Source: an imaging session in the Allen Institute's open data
# Deep visual cortex in a mouse that ran, stopped and probably fell asleep

Sixty-four minutes into this session the mouse was motionless, its pupil had shrunk to about a third of its waking diameter, and the neurons in view had fallen to a fifth of their running activity. Then its eye began to dart about, and the cortex came alive. For 108 seconds, most of them in front of a blank screen, deep excitatory neurons were at least as active as they had been while the animal ran and watched pictures. The busiest were mostly not the cells those pictures had driven. Then the pupil sprang open and other cells took over.

This was very probably a bout of rapid eye movement (REM) sleep with the eye open. Brain waves and muscle tone were not recorded, so I call it REM-like. The accident lets us follow the same 129 neurons through running, deepening rest, apparent sleep and waking. Both the strength of their visual responses and which of them were most active changed with the animal's state.

## The circuit and the experiment

The cells lie 375 µm deep in primary visual cortex, probably in upper layer 5. Pyramidal neurons at this depth combine input from the thalamus, the layers above and other cortical areas, and carry much of the area's output. Here excitatory cells made the calcium indicator GCaMP6f and were imaged 31 times a second. "Activity" means the summed size of their calcium events, which favours bursts over single spikes. The neuropil, the mesh of dendrites and axons between the cell bodies, gives a pooled signal from many more neurons. Its glow also leaks into each cell's fluorescence and has been largely subtracted.

The mouse, a 109-day-old male, had learned to lick for water when a repeatedly flashed photograph changed. It had seen these eight photographs in 13 earlier sessions. This was its first passive session, with the spout withdrawn. For an hour, images appeared for 250 ms every 750 ms, with 352 changes and 198 omitted flashes. Five minutes of grey screen came before and after, and ten repeats of a 30-second film closed the session. The neuropil response reached half height about 80 ms after each flash began, as expected if stimulus and recording are aligned.

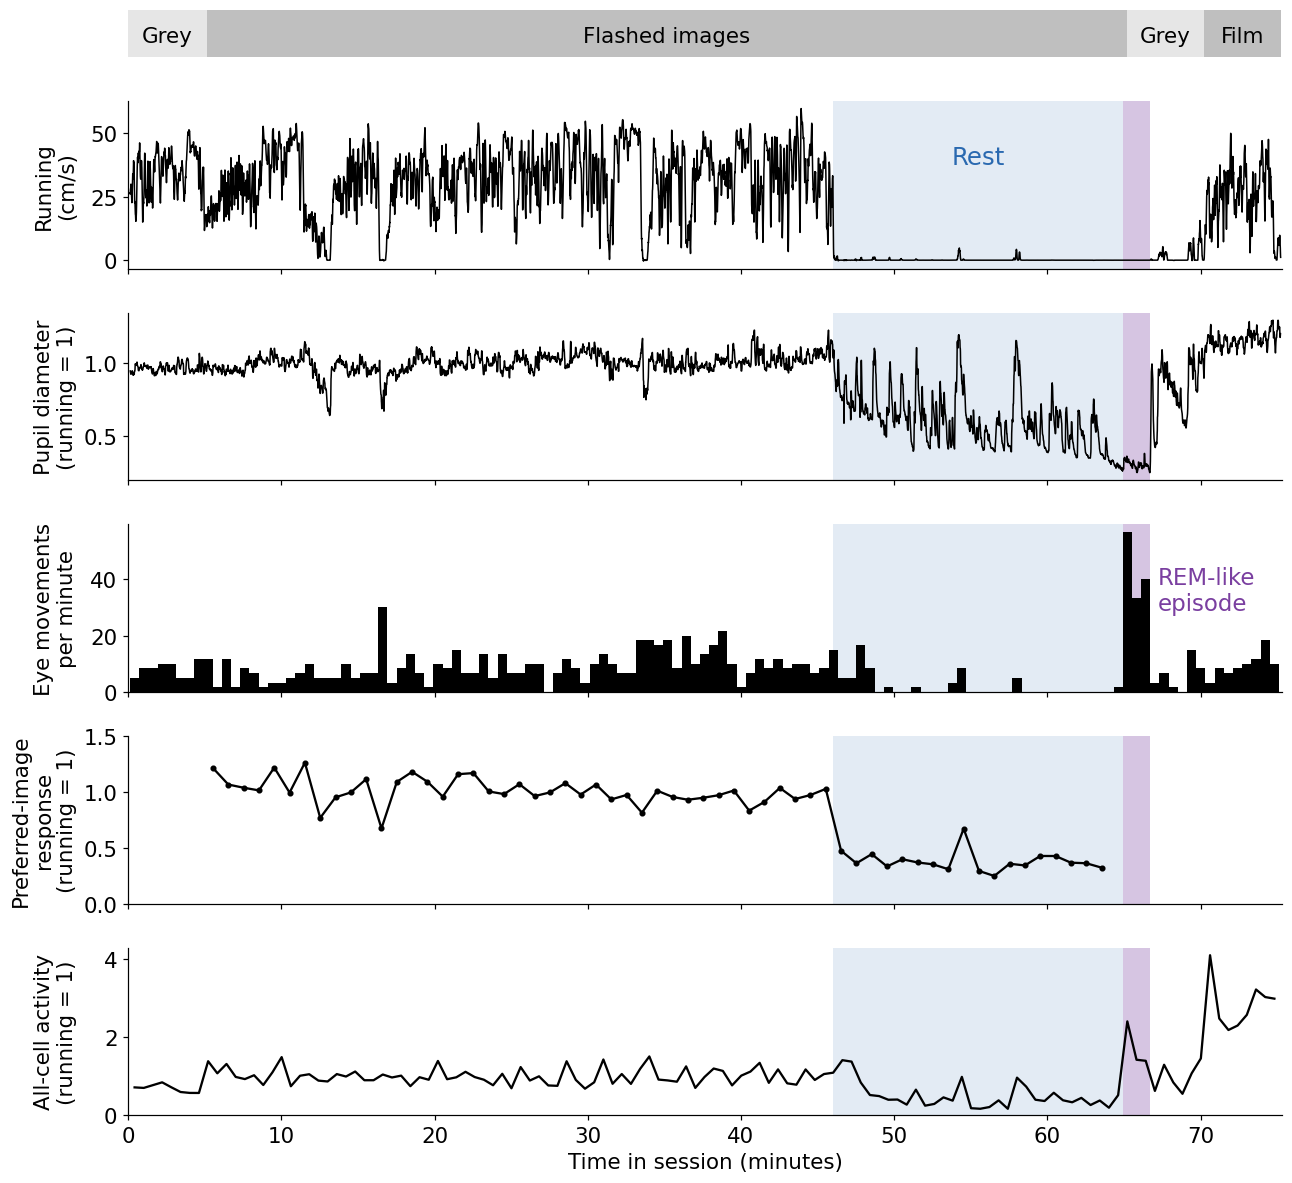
The mouse ran for most of the first 46 minutes, at about 35 cm/s, and then stopped. During the next 19 minutes, which I call rest, its pupil repeatedly widened and narrowed on a downward course and its eye almost ceased to make quick movements. Rest probably mixed quiet waking with non-REM sleep. The REM-like episode followed, and the mouse was running again during the film.

## 1. When running stops, image responses fall to a third within a minute

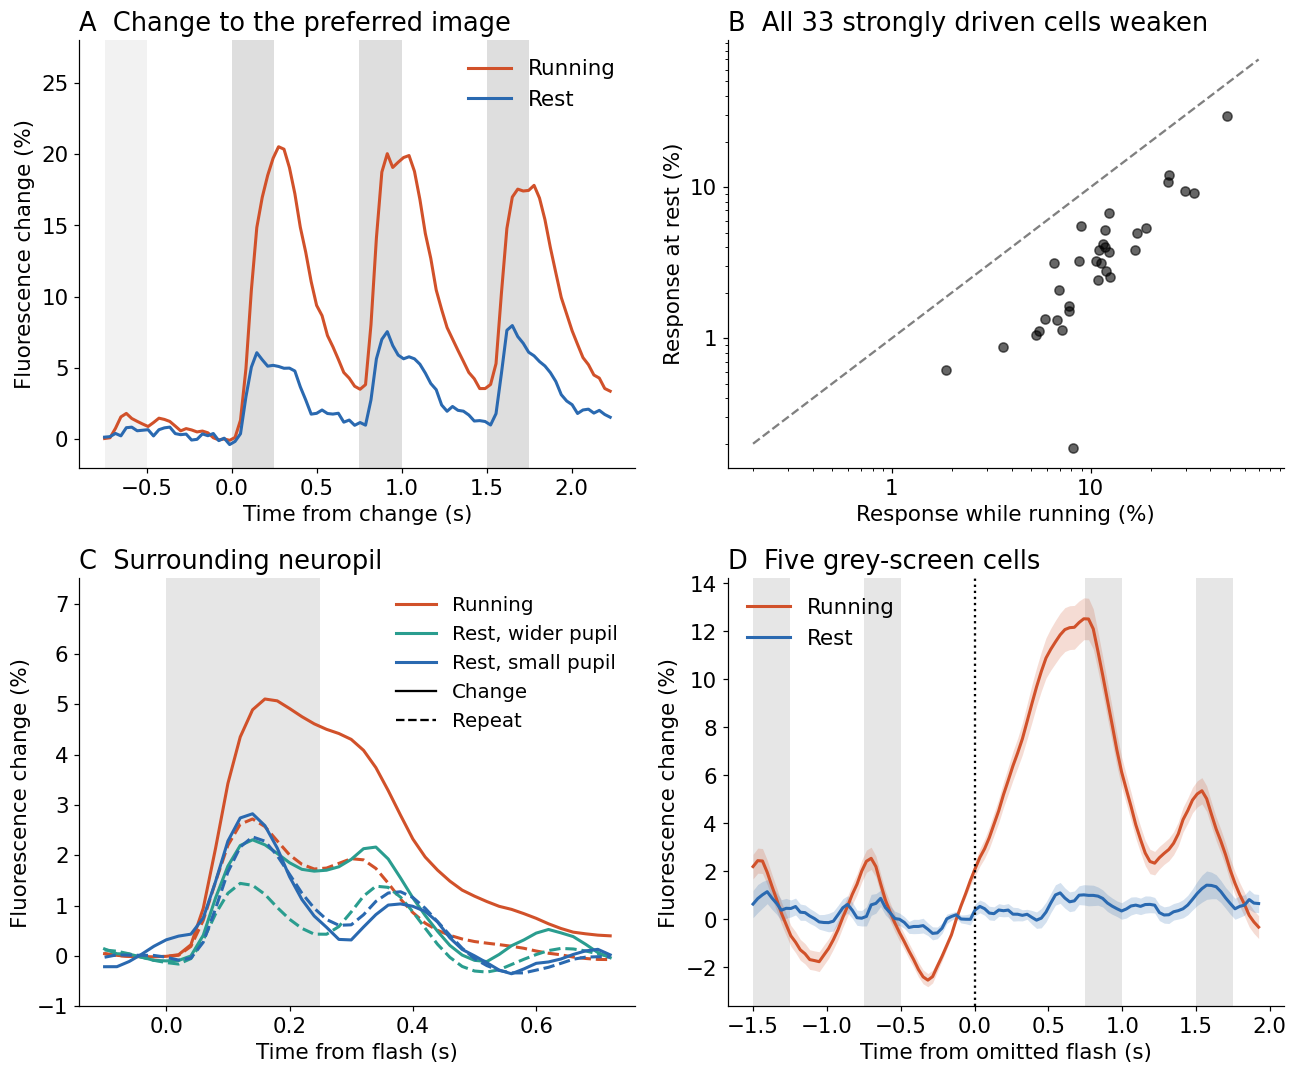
During running, 102 of the 129 cells distinguished among the photographs, many of them weakly. Thirty-three were strongly driven, brightening by more than 5% to their best image, and 31 of these responded substantially to only one or two images. Their preferences were stable: 32 of the 33 kept the same favourite from the first half of the running period to the second.

At rest every one of the 33 weakened (panels A and B). Their mean response to the preferred image fell from 13.1% in the later running period to 4.6%. The fall was a step. Responses were at full strength in the last 30 seconds of running, at about 60% in the first 30 seconds of stillness, and at just over a quarter in the next 30. Most tuning survived, with 22 cells keeping their favourite.

Bleaching or gradual habituation would not make such a step, and brief pauses earlier in the session also halved the responses. The eye is unlikely to be the main cause either, although the pupil shrank, the gaze drifted and the lids narrowed. In resting moments when the pupil was nearly as wide as during running, responses reached only about half, and when the eye pointed in its usual direction they reached about 40%. Yet when the resting mouse took a few steps, at only 3 cm/s and with its lids still narrowed, they returned to about 95% (43 flashes). Speed itself hardly mattered, since slow walking and fast running gave almost equal responses.

The cells thus behaved as though a gain switch had been thrown. Other work shows that locomotion roughly doubles visual responses while sparing tuning (Niell and Stryker, 2010), partly through acetylcholine and VIP interneurons, which release pyramidal cells from inhibition (Fu and colleagues, 2014). Withdrawal of that support is the likely mechanism here, although no interneurons were recorded.

## 2. In deep rest the images still arrive, but a change no longer stands out

The neuropil kept answering the flashes at rest (panel C). Its first peak to a repeated image fell from 2.7% during running to 1.4% at rest with a wider pupil, then grew back to 2.3% when the pupil was below half its running diameter. The strongly driven cells had no such rebound, and gave only 28% of their running response in this small-pupil state. The cells still carried information. A readout trained on the running population named the image on 96% of later running flashes and on 48% of these small-pupil flashes, against 12.5% by chance.

What faded was the emphasis on a new image. During running, a change evoked 2.1 times the neuropil response of a repeat. At rest with a wider pupil the ratio was still 1.9. With a small pupil it was 1.0 (95% interval 0.5 to 1.6), partly because the response to repeats had grown. The strongly driven cells also lost the emphasis, with ratios of 1.4, 1.4 and 0.9. Only 32 changes fell in the small-pupil state, and the eye had drifted sideways by then, so this result is less secure than the loss of gain.

Meanwhile the surrounding tissue increasingly fluctuated as a whole. Neuropil fluctuations at 1 to 4 Hz that were not locked to the flashes more than doubled in amplitude from running to small-pupil rest. The cell bodies did not detectably join in: flash-to-flash variations in two cells' activity correlated at about 0.02 in both running and rest. During running, strongly driven cells with the same favourite image were loosely coupled, their fluorescence correlating at 0.05 against 0.01 for cells with different favourites.

A plausible reading is that the first volley from the thalamus still reaches a drowsy cortex, while the local amplification that prolongs it and favours a new image needs arousal. A drowsy cortex may also adapt less to a repeated picture. The slow fluctuations resemble those of non-REM sleep. The neuropil is not a pure measure of input, however, so the site of the loss remains a guess.

## 3. The cells that answer a missing image are cells that like a blank screen

When a flash was omitted during running, 14 cells (11%) became more active. They could be taken for detectors of a broken expectation, but their behaviour before any image had appeared suggests something simpler.

As the mouse ran before the opening grey screen, five cells produced 67% of all activity, and one alone produced 45%. The same five gave the five largest omission responses. Each flash pushed them down, and they began to recover in every ordinary gap. When a flash failed to come they kept climbing, to about 13% on average, until the next image cut them off (panel D). They did so whether or not the mouse slowed down.

At rest this response vanished. The five cells rose by less than 1%, and no cell responded reliably to the 48 omissions. Their combined activity, which the flashes had held at 31% of its opening level during running, dropped to 4%. It stayed low in the REM-like episode, at 13%, even though the screen was grey again. After waking, with the mouse barely walking, they returned unevenly: one reached five times its opening level and the other four only 6 to 57%.

These neurons probably receive a steady excitatory drive in the alert, moving animal and are inhibited by images. An omission would simply give them longer to recover. That agrees with electrical recordings in this task, in which visual cortical firing ramps without interruption through the time of the missing image (Nitzan and Buzsáki, 2025). No prediction is needed to explain it, although this session cannot exclude one.

## 4. The REM-like episode recruits three quarters of the cells

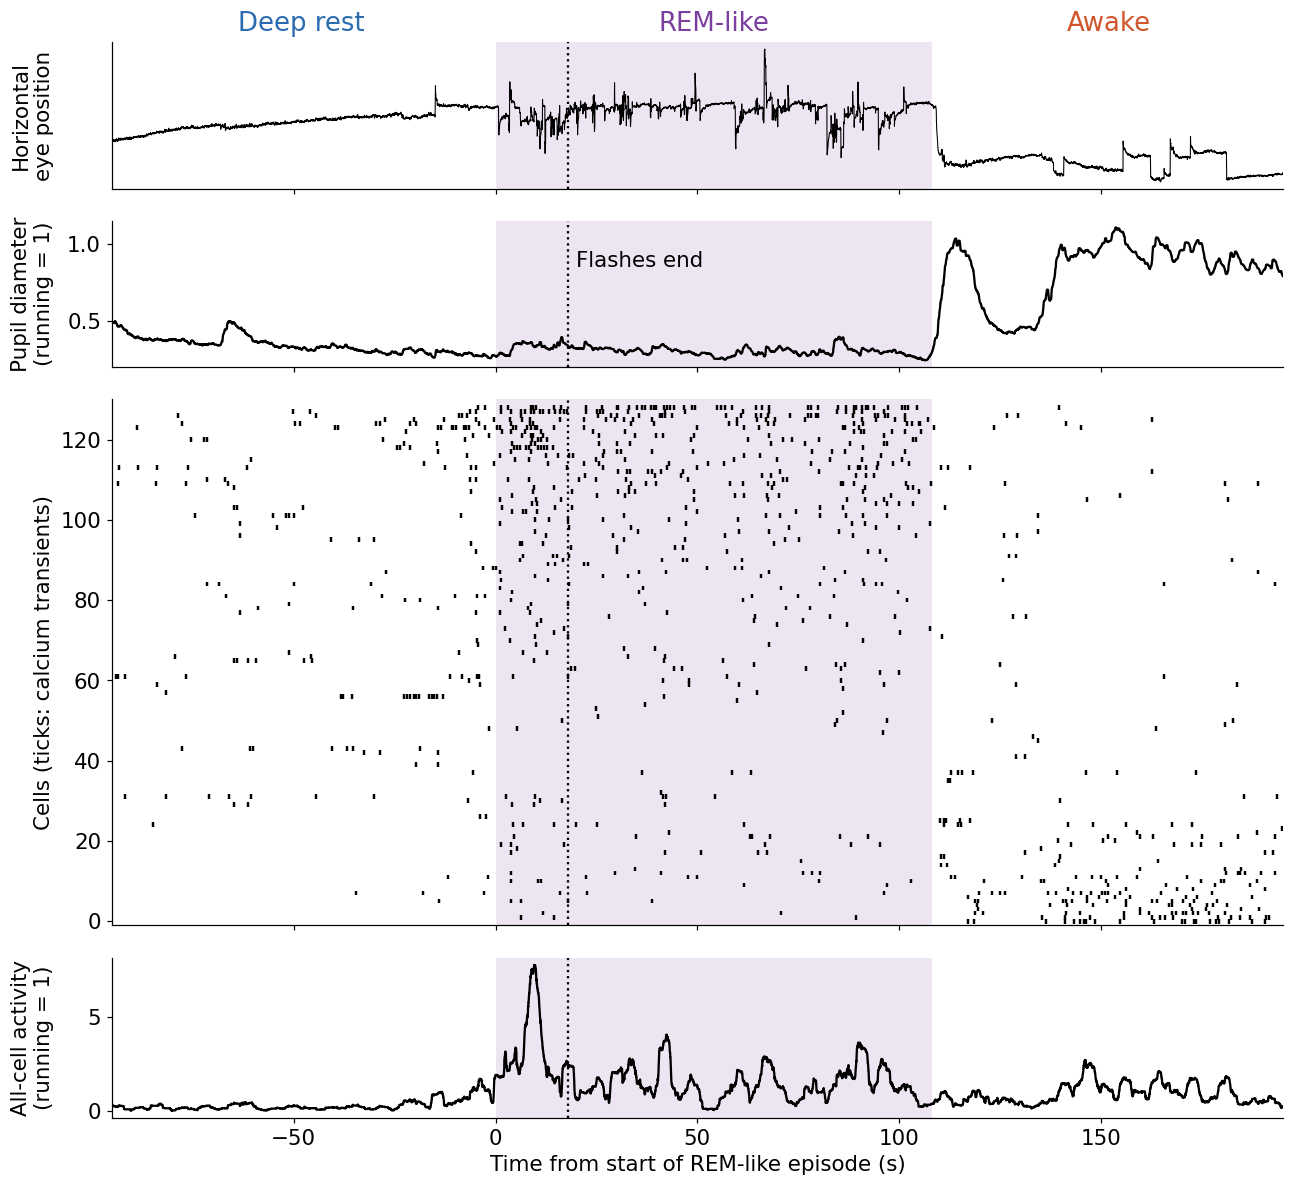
The episode began 18 seconds before the flashes ended, so the end of the stimulus did not trigger it. The eye made 77 rapid movements in 108 seconds, or 43 a minute. It had made about 9 a minute during running and none in a 90-second stretch of deep rest shortly before. The wheel stayed still, the eyelids drooped and the pupil stayed at 30% of its running diameter. At the end the mouse blinked and its pupil tripled in diameter within four seconds.

The cells stirred before the flurry of eye movements did. Taking activity during running as 1, the population sat near 0.2 until half a minute beforehand and reached 0.9 in the last ten seconds. It surged to 3.7 in the first ten seconds of the episode, while images were still flashing. It averaged 1.4 on the blank screen and 1.7 over the whole episode, nearly seven times the level of deep rest, with 116 of the 129 cells rising above that level. The excess over running came from larger calcium transients. Counted one by one, they were about as frequent as during running and three and a half times as frequent as in deep rest.

In the figure the cells are ordered to show the handover at waking. The broad activity stopped, and about half a minute later, as the mouse began to step, a small group of grey-screen cells took over.

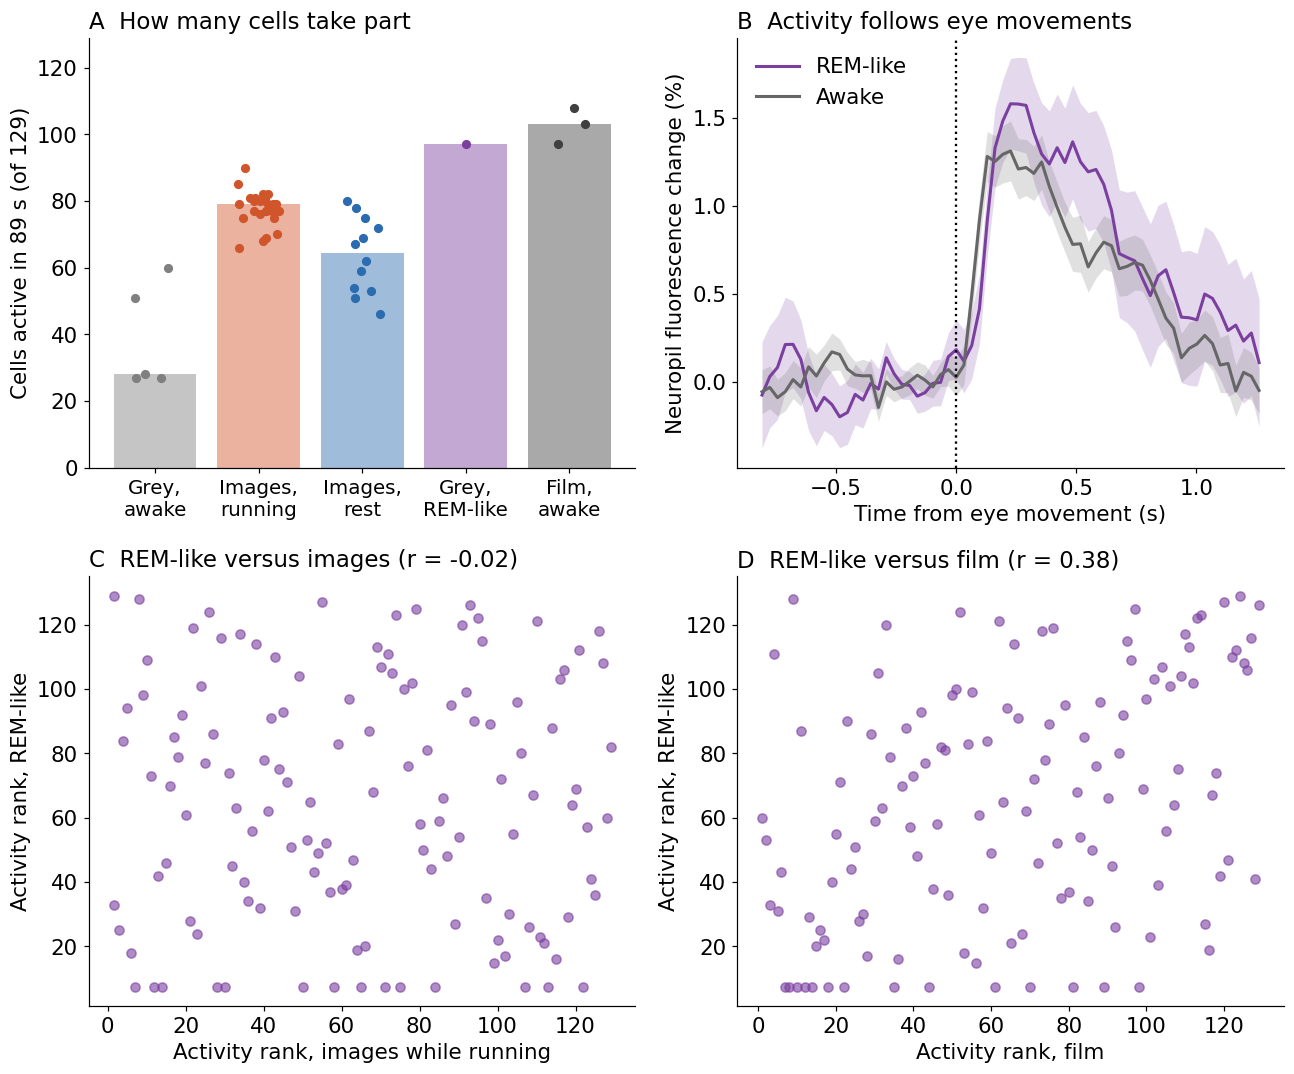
The fairest comparison uses the 89 seconds of the episode that had a blank screen (panel A). In that time 97 cells produced a clear calcium transient. In equal stretches before the same screen, the awake mouse used 27 to 60 cells. Photographs during running recruited 66 to 90, and the film 97 to 108. With nothing to see, the episode thus rivalled the best stretches of visual stimulation.

Movement of the brain is an unlikely source. The tissue shifted slowly during the episode, but it jittered no more than in deep rest and much less than during running. Nineteen of the 20 most active cells also fired during the film, after that shift had reversed. Background glow is also unlikely. With the surrounding neuropil signal removed entirely, 88 cells remained active, against 20 to 53 on the waking grey screen. The neuropil actually dimmed, by up to about 5%. That would fit the strong dilation of blood vessels seen in head-fixed mice in REM sleep (Turner and colleagues, 2020), since blood absorbs light, although a shift in focus could also dim it.

Wide-field imaging has shown that visual and retrosplenial areas dominate cortical activity in mouse REM sleep, and that their activity promotes entry into it (Wang and colleagues, 2022). The build-up and broad recruitment here may be the cellular form of that pattern, plausibly driven by the return of acetylcholine. It is not a general rule for cortex: layer 2/3 pyramidal cells have been found to grow quieter in REM sleep (Niethard and colleagues, 2021). Depth or area could explain the difference.

## 5. The episode does not favour the cells that the photographs drove

After an hour of the same eight images, one might expect their cells to lead the activity of sleep. They did not. A cell's activity during the blank-screen part of the episode was unrelated to its activity during images and running (rank correlation −0.02, panel C). A short sample is not the reason, because equally short stretches of running correlated with the remaining running time at 0.69 to 0.88. The episode also had a consistent cast of its own, its two halves correlating at 0.47.

The 33 strongly image-driven cells made up 26% of the population and supplied 20% of the activity. Cells sharing a favourite image were not detectably more coordinated than other pairs (p = 0.3). That last test is weak, as it found no such grouping on the waking grey screen either.

The episode did resemble the film (0.38, panel D). Ten of its 20 most active cells were among the film's top 20, whereas three were among the top 20 for the photographs, the number expected by chance. The resemblance held, at 0.31, after allowing for how cleanly each cell was recorded. It had a rival, though: the sparse activity of the preceding 90 seconds of deep rest predicted the episode equally well (0.38, or 0.24 with the same allowance). Small-pupil rest as a whole did so less well (0.26).

The film came afterwards, so this is no replay of that day's viewing. The film also evoked 2.8 times the activity of the photographs, although these were on the screen only a third of the time. My guess is that rich moving scenes and internal drive both reach a pool of readily bursting cells that eight familiar still pictures largely miss. One short episode cannot rule out replay at other times.

## 6. Activity rises after eye movements, in the episode and in waking

Within the episode, the neuropil brightened by about 1.4% after an eye movement, peaking roughly a quarter of a second later (58 movements on the blank screen, panel B). The cells followed less reliably. Their activity was about 20 to 45% higher in the half second after a movement than just before it, depending on which movements are counted, a rise near the limit of detection. Nothing built up in the preceding half second, so this patch of cortex gave no sign of initiating individual movements.

In REM sleep, waves from the brainstem travel through the thalamus to visual cortex around the time of eye movements, and they are one candidate cause. But eye movements of the awake mouse before the same grey screen were followed by a very similar neuropil rise, of 1.1%. The response therefore need not be special to sleep. It could be a copy of the eye-movement command, or ordinary vision as the screen's edges sweep across the retina of an open eye.

## 7. The mouse stops braking for changes while its cortex keeps marking them

Early in the session the mouse still reacted to changes, although it could earn nothing. In the first 13 minutes of images it slowed by 10 cm/s more after a change than after a repeat. Braking began after about 150 to 200 ms, later than the cortical response. Thereafter the extra slowing was only 1 to 2 cm/s, no longer distinguishable from none.

The cortical emphasis on change did not fade with it. Neuropil responses to changes and repeats both shrank by about a fifth, leaving their ratio at 2.1 in the first half of running and 2.2 in the second. The cells' enhancement persisted on trials without braking. For a given image, the size of their early response did not predict how hard the mouse would brake (correlation 0.00 across 205 changes).

The braking may be a remnant of pausing to lick, which wanes when no water comes. It also varied with the image, from none to 13 cm/s, and tended to be greatest for the images that drove the neuropil most, so a startle-like reaction is possible. In either case, my guess is that the loss of interest arose outside this patch of cortex.

## What this session shows

In this one mouse, deep visual cortex largely kept its image preferences while its output changed greatly. Alert running brought strong responses, an emphasis on change and a few cells that fired whenever the screen was blank. Rest weakened the first within a minute and nearly silenced the last, and the emphasis on change faded as rest deepened. The REM-like state then activated most of the population without any picture at all. There was only one descent into rest and one such episode, so the numbers describe this occasion. They also show that "passive viewing" can include an animal that is very likely asleep.

